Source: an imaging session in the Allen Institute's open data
# One visual cortex neuron: inputs that disagree about orientation but shift their timing together

The neuron described here fires for bars drifting along one oblique axis and for little else. The synapses sampled on its dendrites give little hint of this. Their preferences are spread evenly over all orientations, and a quarter of them go quieter when a grating appears. Taken together, they release at least as much glutamate for two gratings the cell ignores as for the one it prefers.

What these inputs do share is a shift in timing. Many release glutamate in pulses, one for each passing bar. From trial to trial the pulses slide earlier or later together, sometimes by more than a fifth of a second. The slide reverses when the grating reverses. It jumped during three bouts of movement and relaxed over a minute or so. This is what a shift of gaze would do. The eye was not recorded, but its position appears to be readable from the dendrites of a single cell.

## The cell and the experiment

A pyramidal neuron in the upper layers of primary visual cortex collects thousands of excitatory synapses, from its neighbours, from layer 4, from the thalamus and from other cortical areas. How that mixture becomes a selective output is easiest to study when input and output are seen at once.

This neuron, presumably a layer 2/3 pyramidal cell, carried two sensors. A green one, iGluSnFR4f, brightens when glutamate arrives at the membrane. It reports what axons deliver to a synapse, not the current that follows. A red one, jRGECO1a, reports calcium, which rises in the cell body when the neuron fires. A fast two-photon microscope followed the cell body and stretches of dendrite in two planes, about 75 and 110 µm deep. Responses below are changes in fluorescence, as a percentage of each site's level when it is quiet.

The mouse was a 16-week-old female, head-fixed on a disc. For 33 minutes she viewed full-field gratings drifting in eight directions, two seconds on and one second off, with 78 usable repeats of each. The pattern repeated every 25° of visual angle, and two bars passed each second. Neither running nor the pupil was recorded, so small movements of the brain are the only sign of her activity.

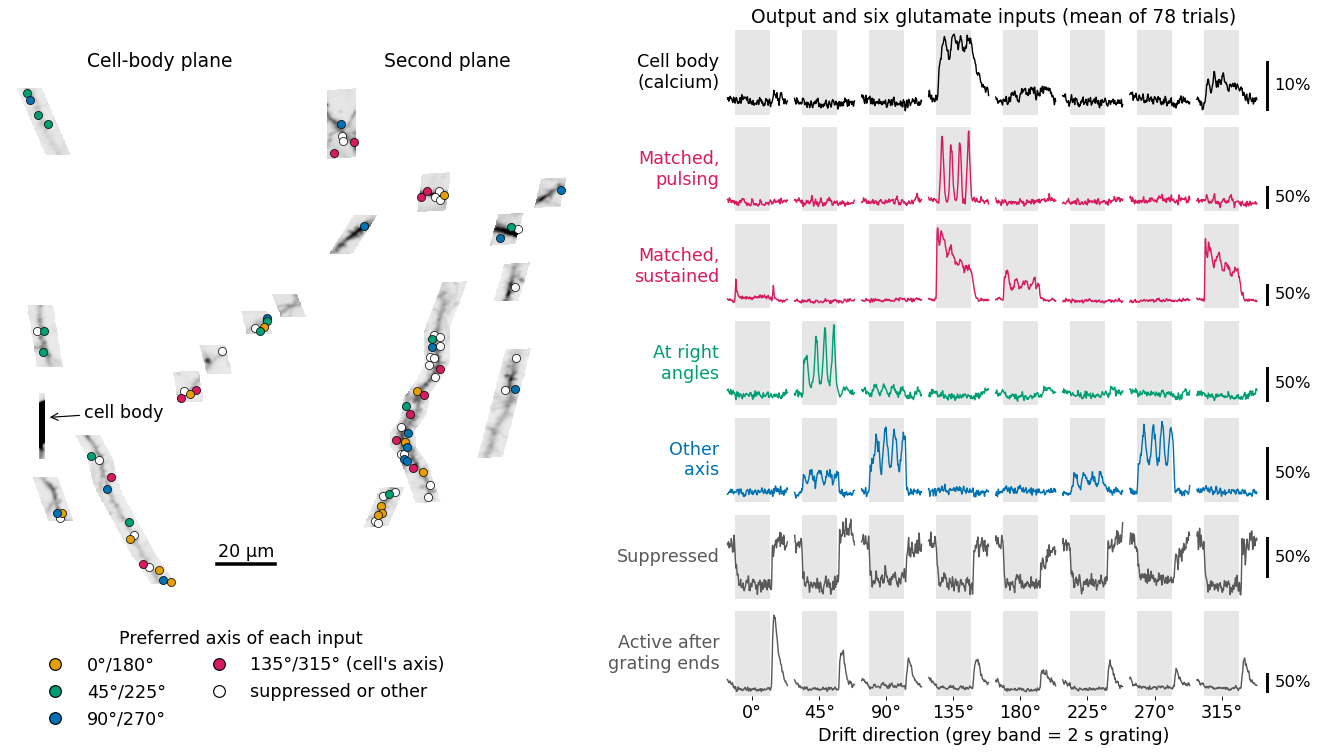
The figure shows the 87 sites that carried real glutamate transients, on 16 stretches of dendrite. Each site is probably one synapse or a few close neighbours, and is called an input here. Twelve stretches, holding 45 inputs, showed a clear calcium rise when the cell body fired, as expected if spikes travel back into them. On the other four, which hold the remaining 42, the rise was weak or undetectable. They may be remote branches of this cell or belong to another.

Everything measured here comes from this one session, and from a small fraction of one neuron's synapses.

## A sharp output from a mixed input

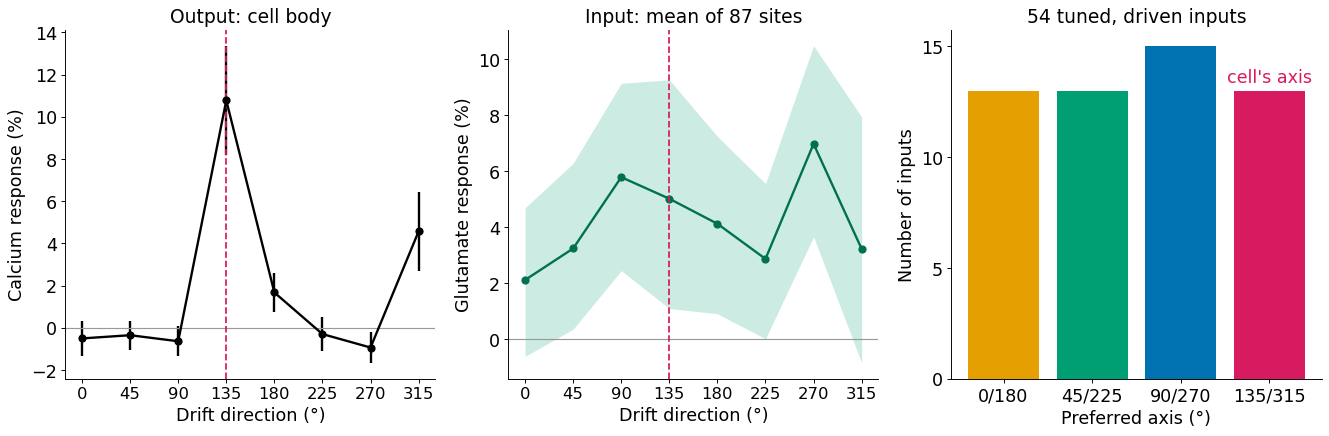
**The sampled inputs do not predict the cell's preference.** Calcium in the cell body rose by 10.8% for drift toward 135°, by 4.6% for the opposite direction and by 1.7% for the neighbouring 180°. The other five directions gave no rise. Distinct calcium events, probably often bursts of spikes, occurred on 57 of the 78 trials at 135°. They occurred on none at 90° and two at 270°.

The inputs were informative too. Their joint activity identified the direction on 98% of held-out trials, where guessing gives 12.5%. Gratings drove 56 of the 87, and 54 of those were tuned. But only 13 of the 54 preferred the cell's axis, while the other three axes claimed 13, 13 and 15. Every direction recruited about the same number of inputs, between 28 and 33.

Averaged over all inputs, glutamate rose by 5.0% at the cell's best direction. It rose by 5.8% at 90° and 7.0% at 270°, where the cell was nearly silent, and by about 2% to 4% at the other five. On a scale of orientation selectivity from 0 to 1, the cell body scored 0.91, the median tuned input 0.49 and the pooled input 0.21.

The mismatch does not come from the doubtful branches. On the twelve confirmed stretches, the pooled response was 5.7% at 135° against 7.3% and 7.7% at 90° and 270°. The total green light from the dendrites, with no choice of sites, also favoured the 90°/270° axis. Nor did synchrony single out the preferred grating: the pooled twice-per-second ripple was 2.1% at 135° and about 3.6% at 90° and 270°.

Two observations pull the other way. Four of the five inputs with the largest responses did prefer the cell's axis, although the top two lay on a doubtful branch and matched inputs were not reliably larger as a group. And the sample is too small to rank the leading directions: when the inputs were redrawn at random from those recorded, 135° came out on top 17% of the time. A modest bias toward the cell's preference could therefore exist across the whole tree. The pooled input still comes nowhere near the sharpness of the output.

Other work has found mixed orientation preferences along the dendrites of such cells (Jia and colleagues, 2010). It has also found that summed spine signals tend to match the cell's preference (Chen and colleagues, 2013), which this sample does not reproduce. Besides the small sample, one candidate explanation is unequal weighting, since a glutamate sensor cannot see how strongly a synapse responds. In mice, connections between similarly responding neurons are the strongest (Cossell and colleagues, 2015), although in ferrets synaptic strength was unrelated to orientation preference (Scholl and colleagues, 2021). The spike threshold could sharpen a small advantage in either strength or number. Inhibition and the unseen branches may contribute as well.

**A quarter of the inputs go quieter during gratings.** Averaged over the two seconds, 22 of the 87 inputs fell for at least one direction and rose for none, though a few of them gave brief rises along the way. The typical fall was about 12% at the most effective direction. Four inputs fell for all eight. The most strongly suppressed, shown in the first figure, fell by about 50% of its quiet level, which is 28% of its brightness between gratings. At three inputs with sustained suppression, the fall was half complete in about 65 ms. Driven inputs reached half their initial rise in about 90 ms. The fall was not a general darkening of the tissue, since the background brightened slightly.

Nine inputs, five of them from the suppressed group, gave a burst when the grating ended. It peaked about 210 ms afterwards, at an average of 29%. None of the nine was excited by gratings overall.

A grating therefore changes which axons are active, adding some and withdrawing others. This is one reason why the pooled response is only a few percent when the median tuned input rises by 29% at its best direction. Neurons suppressed by contrast are known in the mouse retina, thalamus and cortex, and could supply these synapses. So could ordinary cortical neurons that are inhibited by a full-field pattern and rebound afterwards. With gaps of only one second, steady activity in the blank cannot be fully separated from rebound.

## The inputs shift in time together

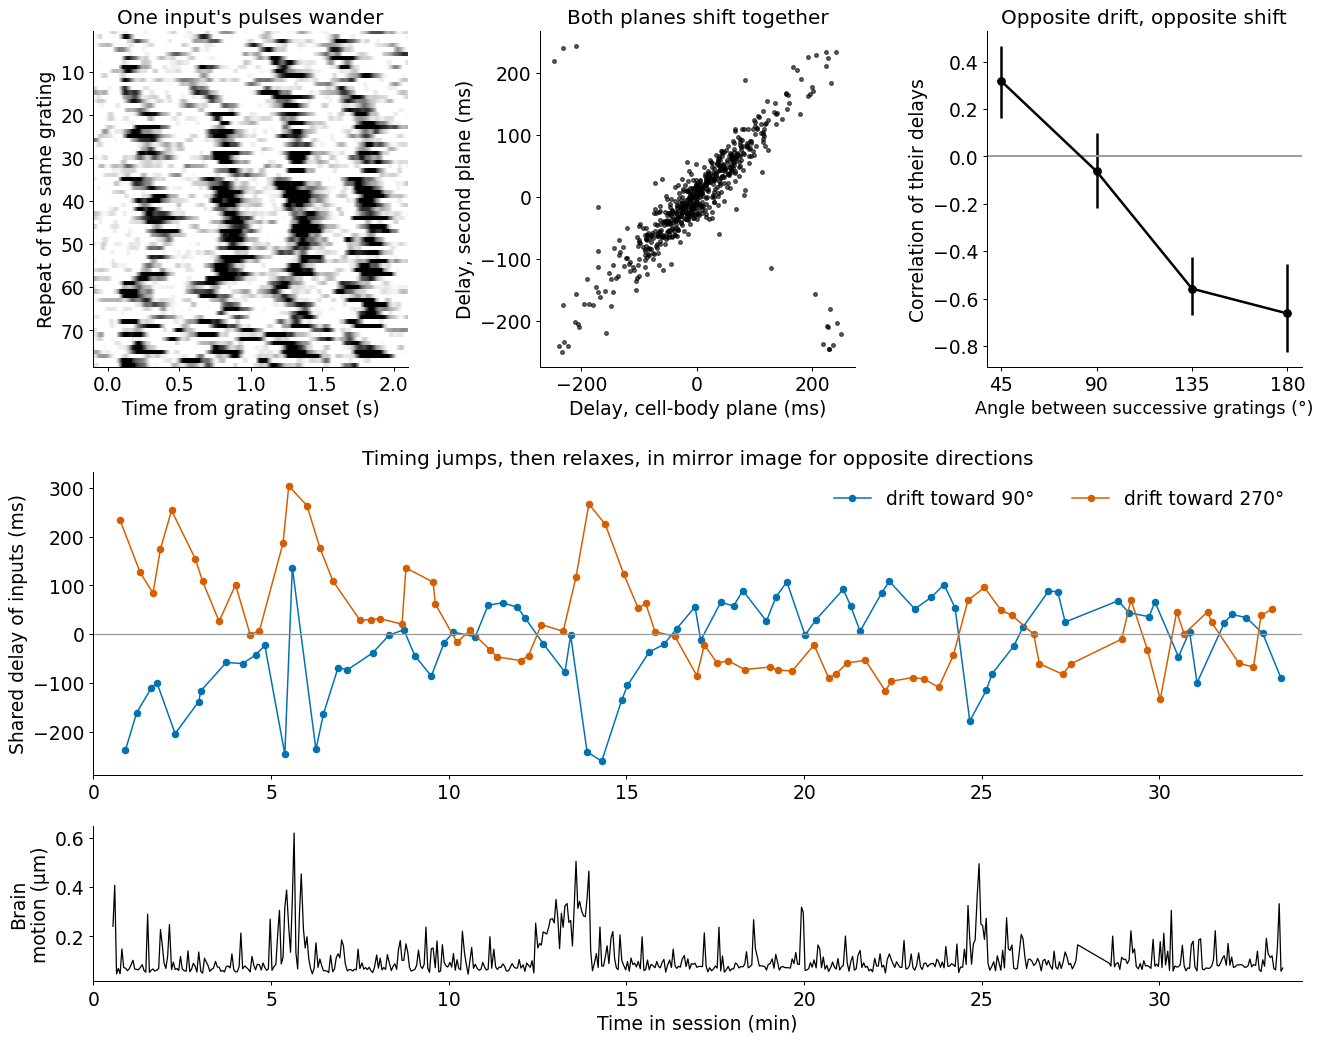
**The timing of the inputs shifts as a whole, with the geometry of an eye movement.** An input with a small receptive field is excited whenever a bar crosses it, here every 500 ms. Some of this rhythm was present at 81 of the 87 inputs. Different inputs pulsed at different points in the cycle, so their rhythms largely cancelled in the sum. Yet the pulses did not keep a fixed time on repeats of the same grating, as the upper left panel shows. The typical trial was 45 ms early or late, and 17% of trials were off by more than 100 ms.

The shift was shared across the tree. Separate sets of inputs in the two planes gave nearly the same delay on each trial, with a median disagreement of 14 ms. Their correlation was 0.81, against at most 0.14 for shuffled trials. The few points in the far corners of the scatter plot are also agreements, because half a cycle early is the same as half a cycle late. The same ambiguity probably explains the stray blue point near minute 6 in the time course.

A drowsier brain or a faulty clock would delay all gratings alike. That is not what happened. If the inputs ran late for one grating, they tended to run late for the next when it drifted in a similar direction (correlation 0.32). There was no relation when it drifted at right angles (−0.06). When it drifted the opposite way, they ran early (−0.66). The first response to the grating's appearance also barely moved. Between groups of trials whose pulses differed by 210 ms, it differed by about 15 ms.

This pattern follows if all the receptive fields have been displaced on the screen. Bars coming from one side then reach them sooner, and bars from the other side later. A slowly changing displacement, estimated from other trials, predicted 51% of the timing variance on a held-out trial and cut the typical error from 45 to 19 ms. A slowly changing common delay predicted none of it.

**The displacement jumps during bouts of movement and then creeps back.** The bars moved at 50° per second, so 100 ms corresponds to 5° of visual angle. On that scale the receptive fields stayed within a range of roughly 12° to 15° for nine tenths of the session. More than four fifths of the variance lay along a single axis, between the 45°/225° and 90°/270° directions of drift.

Each of the three main bouts of brain movement, near minutes 5, 13 and 25, came with a large excursion to the same side. Each excursion took 30 to 60 seconds to relax halfway. Displacement followed movement in the preceding half minute (correlation 0.46) much more than movement still to come (0.12). The link rests mainly on those three bouts and was not obligatory. The longest bout ran for about a minute before the jump came, and some jumps had little movement behind them. The brain's own motion cannot be the direct cause, since the shift outlasted it and depended on the direction of the grating.

Head-fixed mice are known to make rapid eye movements of about 12°, nearly always while trying to turn the head (Meyer and colleagues, 2020). The sizes here fit. A quick eye movement followed by slow drift back to rest is the most probable mechanism, though it remains an inference.

The shifts change how the inputs would be classified. Visual neurons are traditionally called simple if their rhythmic response exceeds their mean response, and complex otherwise. Timed by the screen, only 11 of the 54 tuned inputs were simple by this rule. Timed by the other inputs, 26 were, and the median ratio of rhythm to mean rose from 0.63 to 0.99. Much of this cell's input is thus sensitive to the exact position of a bar, and the wandering timing hides that in averages.

Whether the cell body follows the same shifts is unresolved. After the first 300 ms of the preferred grating, its events clustered in the cycle about equally whether timed by the screen or by the inputs, 0.37 against 0.39 on a scale from 0 to 1.

## What precedes firing

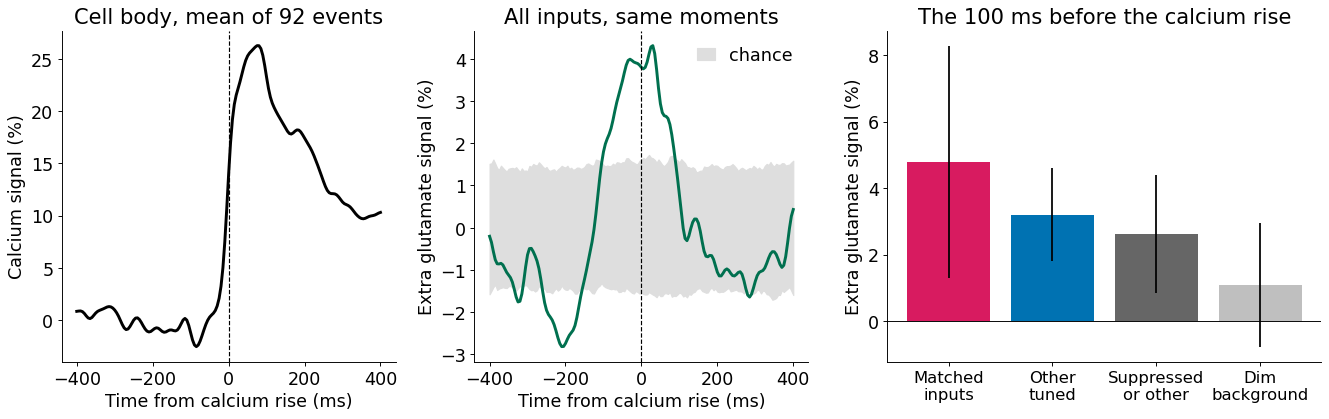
**The cell tends to fire during brief, widespread surges of glutamate.** Even the preferred grating produced only about one detectable calcium event per trial. The figure averages 92 events from the three effective gratings, leaving out their first 300 ms. In the 100 ms before an event, glutamate across all inputs was 3.2% higher than at the matching moment of other trials with the same grating. That is about five times the chance variation of such an average, and more than half the size of the response to the preferred grating itself. It is a tendency, since three events in ten showed no excess. The surge followed a brief dip, began about 100 ms before the calcium rise and lasted roughly a quarter of a second.

The surge was not confined to inputs that shared the cell's preference. Those rose by 4.8%, other tuned inputs by 3.2% and the remaining inputs by 2.6%, with overlapping uncertainty. Dim background spots with no resolved synapse rose by about 1%, within the range of chance. The surge thus seems to be spread thinly over many synapses. It appeared in both planes, remained when the animal was still, and began before any rise in the red light of the second plane. These facts argue against movement or a flicker in the illumination. Nor did the shared shifts in timing account for it.

A plausible reading is that the grating decides whether the cell can fire, while a passing rise in local network activity helps decide when. Inputs with the wrong preference could then still help to push the cell over threshold. The recording shows only that the surge starts before the calcium rise, not that it causes the spikes.

## Order in space and over time

**Neighbouring inputs are no more alike than distant ones.** The tuning curves of inputs 2 to 10 µm apart had an average correlation of 0.01, against 0.04 for inputs more than 20 µm apart. The longest stretch in each plane carried all four preferred axes. Only the 13 pairs closer than 2 µm hinted at more similarity (0.26), and at that distance light or glutamate from one synapse can reach the other.

Trial-to-trial changes in response size were also mostly private. Pairs within a plane correlated at 0.12, largely because one plane slowly brightened as the other dimmed, probably an optical effect. Without it, the average pair correlated at 0.04. The strongest shared pattern accounted for 6% of the variance, against 2% by chance. Inputs with similar tuning were scarcely more coupled than inputs with opposite tuning.

One pair, 75 µm apart, had almost identical tuning (0.98) and pulsed at the same point in the cycle. Their fastest fluctuations barely matched, so two similar neurons are a likelier source than one axon making two contacts. Overall, the dendrites seem to sample many largely independent axons without sorting them by orientation. Sorting by features that full-field gratings do not test, such as position in visual space, remains possible.

**Preferences hold steady while response sizes change.** Between the first and last thirds of the session, the median tuned input kept its tuning curve with a correlation of 0.92, compared with 0.97 for interleaved trials. The best direction stayed the same in 42 of 54 inputs, compared with 47 for interleaved trials. A readout of direction learned in the first third was still 96% correct in the last. Nine inputs gave larger responses and four smaller. Response size in 13 inputs also varied with the inferred gaze, which itself drifted over the session, so such changes need not be synaptic plasticity.

The cell body kept its preference too, but its response did not follow that of its best-matched inputs. The inputs preferring 135° rose from 36% to 50%, though fading of their resting fluorescence could account for about half of that gain. Meanwhile the cell body's response went from 15.6% to 7.3%. Much of that drop reflects a few very large early responses during movement. On still trials it went only from 10.4% to 7.6%, and the red sensor faded by 29% over the same period. There is no firm evidence that the cell adapted.

Movement accompanied 11% of trials. The median input's best response was 9% larger on those trials, which was not reliable across the population; five inputs rose clearly and one fell. The cell body responded by 30% on the six preferred trials with movement and by 9% on still ones. Running is known to boost visual responses, but here three trials in the first six minutes supplied the whole difference, so movement cannot be separated from time in the session.

In this session, the clearest trace that behaviour left on the synapses was in their timing. Each input kept its own preference while their receptive fields appear to have been carried across the screen together, probably by movements of the eye.

